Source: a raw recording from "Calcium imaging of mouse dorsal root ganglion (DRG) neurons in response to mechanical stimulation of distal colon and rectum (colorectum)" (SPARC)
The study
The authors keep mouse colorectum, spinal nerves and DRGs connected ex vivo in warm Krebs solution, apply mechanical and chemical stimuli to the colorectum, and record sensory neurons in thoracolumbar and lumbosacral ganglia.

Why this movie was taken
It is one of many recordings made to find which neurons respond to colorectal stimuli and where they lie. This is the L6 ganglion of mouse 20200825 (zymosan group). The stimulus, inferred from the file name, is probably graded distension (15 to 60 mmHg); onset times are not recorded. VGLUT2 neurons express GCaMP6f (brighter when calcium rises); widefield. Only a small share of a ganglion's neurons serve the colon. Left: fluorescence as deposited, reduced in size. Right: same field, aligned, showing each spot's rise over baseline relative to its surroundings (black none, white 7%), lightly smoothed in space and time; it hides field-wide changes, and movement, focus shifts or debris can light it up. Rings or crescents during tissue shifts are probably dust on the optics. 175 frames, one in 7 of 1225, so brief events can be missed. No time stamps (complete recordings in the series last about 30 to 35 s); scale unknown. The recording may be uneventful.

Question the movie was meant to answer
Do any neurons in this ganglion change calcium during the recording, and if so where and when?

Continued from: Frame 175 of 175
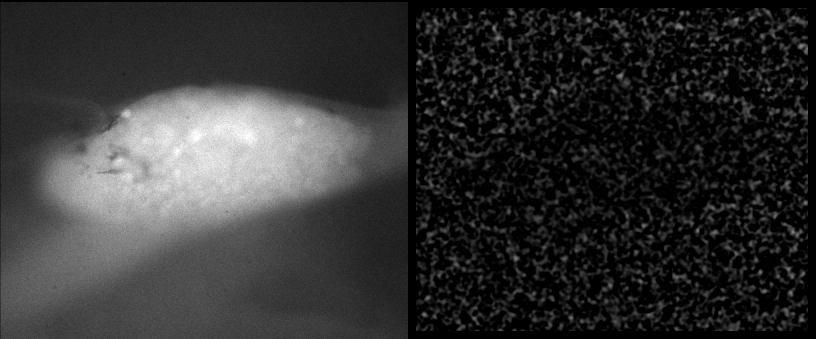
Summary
Sensory neurons of the L6 ganglion carry spikes from the periphery toward the spinal cord. Spikes that invade a soma open calcium channels, GCaMP6f brightens, and pumps and stores then clear the load. Most somata stayed quiet throughout. Times assume 30 to 35 s in total.

A neuron toward the broad end was probably clearing calcium at the start (frames 1 to 5), then very probably fired near frame 34 (6 to 7 s), 77 (13 to 15 s) and 163 (28 to 33 s). One near the tapering end probably fired once (46 to 53, about 8 to 11 s). A third, just inside the lower margin midway along, probably fired near 85, 99 and 127. It then gave the clearest response, building from 134, peaking near 147 (25 to 29 s) and almost cleared by 160, as if a second bout of spikes arrived before the first load was gone.

The whole ganglion was displaced and held three times, each further than the last: frames 8 to 32, 41 to 65 and 107 to 132. The last lit margins and debris without evidence that these were firing.

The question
The movie answers this partly. Yes, at least two neurons very probably changed calcium: the lower-margin cell, above all at frames 134 to 160, and the broad-end cell, whose compact signal recurred at one place near 34, 77 and 163 while margins and debris stayed largely dark. The tapering-end neuron (46 to 53) is a single, weaker event, but it rose and fell while the tissue held still. Outlines such as those at frame 120 are movement. What drove the firing is not settled. The held displacements are probably distension steps, but only the tapering-end event and the lower-margin burst near 127 fall within one, so most of this firing is not locked to them. Weak or brief responses could have been missed.

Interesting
1. The displacements are probably hidden time markers for distension. Each lasts about 24 or 25 frames, near the 5-s steps used in an earlier study with this preparation (PMC6513768). The companion recording of this ganglion at another focal depth also shifts near frames 41 and 107, and some of its somata brighten then. An L6 distension recording from another mouse shifts near frames 8, 40, 73 and 105. Neither recording from this ganglion shows a clear shift near 73, so one step may have been missing or too weak to see. Confidence is fairly high; logged pressure would test it.

2. The lower-margin neuron's longest firing began as the ganglion returned from its largest displacement. It could be an after-discharge, a response to release of stretch, or a soma or axon excited by movement. Its bursts near 85 and 99, with the ganglion nearly still, favour spontaneous activity. Confidence in any link is low. Repeated distensions, and gentle nerve tugs without distension, would separate these.

3. The responders fired at different times, with no visible spread to neighbours, and the broad-end cell fired both as a displacement was released (34) and with no shift at all (77, 163). This could reflect independent spontaneous activity, perhaps raised by zymosan. Confidence is moderate for asynchrony, low for cause. Unstimulated recordings from control and zymosan mice, analysed at the full frame rate, would help.

